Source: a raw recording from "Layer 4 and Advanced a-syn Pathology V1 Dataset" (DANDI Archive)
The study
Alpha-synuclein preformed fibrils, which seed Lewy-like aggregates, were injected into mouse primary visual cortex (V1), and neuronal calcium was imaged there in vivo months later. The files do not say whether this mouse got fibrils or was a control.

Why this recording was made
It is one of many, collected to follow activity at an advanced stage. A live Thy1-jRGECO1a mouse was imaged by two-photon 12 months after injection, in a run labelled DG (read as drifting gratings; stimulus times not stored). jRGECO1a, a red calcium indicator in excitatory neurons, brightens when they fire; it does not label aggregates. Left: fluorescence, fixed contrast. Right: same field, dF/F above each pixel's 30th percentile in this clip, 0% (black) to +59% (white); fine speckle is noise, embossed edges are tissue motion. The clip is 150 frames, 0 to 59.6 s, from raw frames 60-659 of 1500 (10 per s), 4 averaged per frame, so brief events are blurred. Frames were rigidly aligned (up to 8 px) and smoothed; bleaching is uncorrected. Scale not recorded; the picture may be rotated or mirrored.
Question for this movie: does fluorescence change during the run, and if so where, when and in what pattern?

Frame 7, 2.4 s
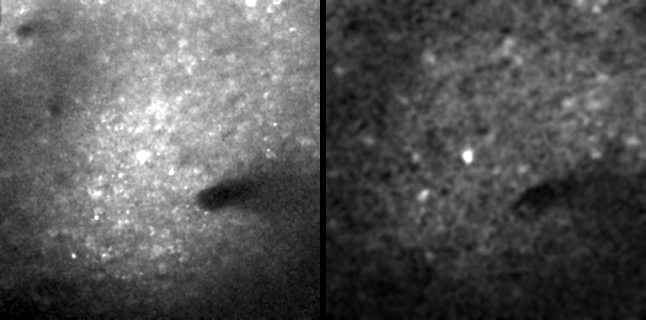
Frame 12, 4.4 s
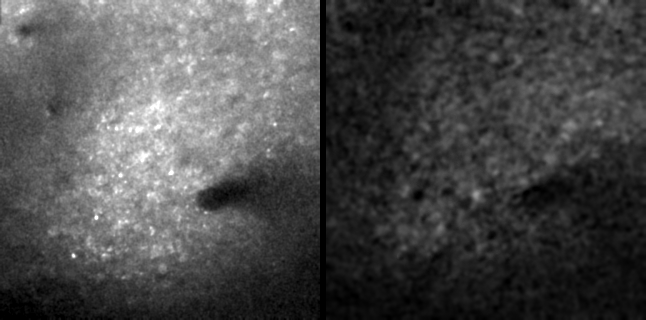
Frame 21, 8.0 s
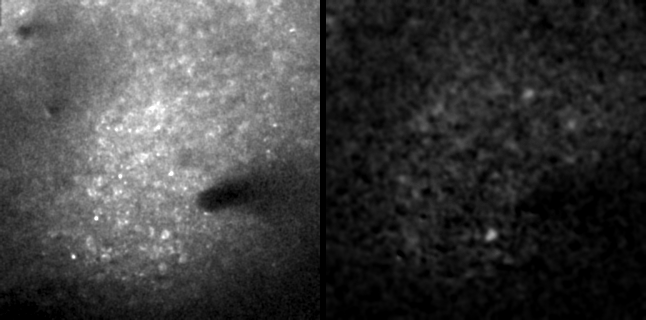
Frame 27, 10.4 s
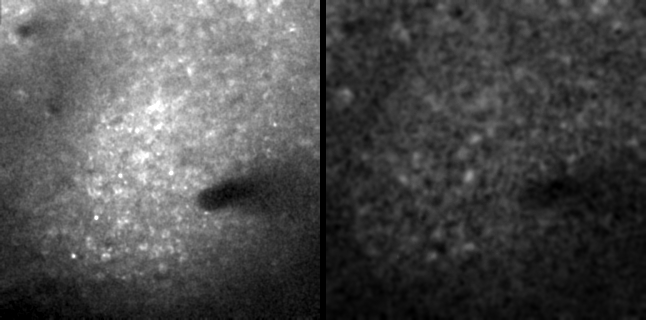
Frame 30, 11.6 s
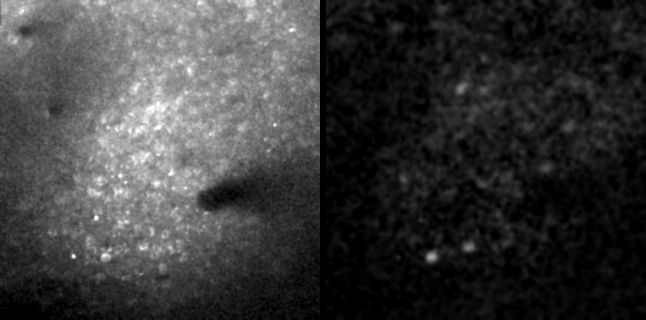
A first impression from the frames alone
Shared neuropil rises appear to keep a hidden clock of about 4 s. The notes call the rises irregular. The nine peak times they list (2.4, 6.8, 10.8, 13.6, 22.8, 26.4, 29.6, 34.8, 37.6 s) all fall 1.6 to 2.8 s into successive 4 s blocks. Some blocks have only a weak rise or none. Several deep lulls (8.0, 12.4, 20.4, 28.0, 40.4, 48.0, 56.4 s) fall 0 to 0.4 s into a block, though others do not. A fixed phase with skipped cycles fits an external trial cycle, such as gratings of varying effectiveness, better than freely wandering arousal. If so, stimulus timing might be recovered from the movie itself. The period was chosen after seeing the peaks, which were picked by eye on a 0.4 s grid.

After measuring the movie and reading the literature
Visual cortex activity keeps a 4-second clock
In 4 of 5 mouse visual-cortex movies labelled as grating runs, the fine pattern of activity repeats every 4.0 seconds, while one spontaneous movie shows no such repeat, so an unrecorded external rhythm, probably the visual stimulus, can be read back from the images.

In 4 of 5 runs labelled as gratings, from three mice, the fine pattern of cortical activity returns every four seconds. One spontaneous run from another mouse does not show this.

First, what is missing. There is no stimulus log, the full raw frames were not available, and there is only one spontaneous control. The rhythm is seen; its cause is inferred.

The first reader noticed that diffuse neuropil rises fell at a similar point in successive 4 s blocks, a period chosen after seeing the peaks. In the pixels, 9 of 10 automatic peaks fall in the claimed window and one does not (R 0.63, p 0.018). The 2.4% cycle keeps its phase through the clip, but against autocorrelated noise it is marginal (p 0.02-0.04). Alone, this would not settle the matter.

Other movies give independent evidence. Field brightness in mouse 1165 follows a 3.99 s cycle (p 0.0003 at 0.25 Hz), though the field mean of the other three DG runs is not significant singly. Summed in raw-frame time without the main clip, the four peak together at 0.247 Hz (p 0.003). The fine pattern is stronger. With local and global brightness removed, its best period is 4.00 s in the main movie, 571, 656 and 513. None of 300 surrogates matched any of these at 4 s, and left and right halves of each field agree. Run 582, the same mouse a month later, fails this test, as does the spontaneous run.

Clip making is an unlikely cause: all six clips were averaged, smoothed and encoded alike, yet two lack the pattern, and clip-time phases scatter. Aliasing of a faster body rhythm by the averaging cannot be tested here, but would have to match in three mice. Residual motion does not explain the line in the main movie or 513; in 571 regression weakens an already weak line. Leaked screen light does not fit cell-sized hot spots and brightness scaling.

I put an external 4 s clock at about 93%, and the grating trial cycle as that clock at about 80%. A slow drift cycle or stimulus-locked arousal remains possible. Phases cluster when counted from recording start, but only at p 0.033 (0.079 without the main movie), so a fixed start is tentative. Prediction of phase between runs was poor, and no direction sequence was confirmed.

Grating-driven, field-wide neuropil in mouse V1 is known (PMC5519560), and Thy1-jRGECO1a cells respond to gratings (PMC6181368). What is left is practical: an unstored stimulus period recovered from a public dataset whose record omits it. It says nothing about fibrils, because each mouse's injection is unknown.

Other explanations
1. Chance alignment of wandering activity, period picked after the fact: about 3%. For: marginal in the main clip alone. Against: 4 of 5 DG runs give the same period.
2. Instrument or file artefact: about 2%. For: 4 s is exactly 10 clip frames. Against: absent in the spontaneous movie and 582, made identically; clip-time phases scatter; pattern survives removal of local and global gain.
3. Aliasing of a faster rhythm (breathing, heartbeat) by 4-frame averaging: about 1%. Against: it would need the same alias to about 1% in three mice. Not tested on raw frames. The 0.5 Hz component in 513 could be an alias of a 2 Hz rhythm, so the harmonic is weaker evidence than the line.
4. Screen light leak as main cause: about 1%. Against: near-proportional to brightness with cell-sized hot spots. 513 has a 1.5-count intercept, so a small part is possible.
5. Stimulus-locked movement or arousal as main driver: about 5%; still needs the external clock. Against: motion regression strengthens the line in main and 513, leaves 656 unchanged, but reduces it in 571 (R2 0.09 to 0.06); image correlation covaries with brightness, and depth motion is only partly controlled.
6. Grating drift cycle of 4 s rather than trial cycle: perhaps 10%, not separable here.

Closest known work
PMC5519560 (opened, passages; nearest): mouse V1 neuropil responds strongly and reliably to drifting gratings and fluctuates coherently across the field. Same: widespread stimulus-locked neuropil rises. Differs: OGB/GCaMP6s, known stimulus times (0.5-0.6 s gratings, 1.5 s blanks), no fibril study. Left as new: only the 4.0 s period recovered blind from this dataset.
PMC6181368 (opened, passages): Thy1-jRGECO1a V1 cells respond to gratings in 8 directions. Same indicator line type and stimulus; differs in known timing and no fibril study.
PMC8643497 (opened, passages): cortical imaging after striatal synuclein seeding; passages seen describe no gratings and neuropil is corrected away.
PMC6971207 (listing only): V1 imaging with phase-reversing gratings.
A search for recovering stimulus timing from neuropil gave no direct match.

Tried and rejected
Single-clip field mean as proof: too weak. Leave-one-out prediction of phase at exactly 4 s: failed to convince (main 0.435 at zero shift, 16% of shifts as good; 656 41%, 513 39%). Sparse single-cell events locked to one common phase: not found (R 0.02-0.18); same-cell intervals favour about 4 s only in main (n 42) and 656 (n 80). Active-pixel fraction peaks at 0.25 Hz mainly in the main movie. A 32 s direction sequence, suggested by peaks at 12, 20, 32 s: not confirmed after removing the cycle mean. 656 field mean fits best at 0.225 Hz with a harmonic, se 0.028. First half of 513 alone gives 6.95 s for the fine pattern. The first pattern test could carry global gain, so it was repeated with gain removed and against surrogates. Motion, codec or duplicate frames, and additive light: rejected as main causes.

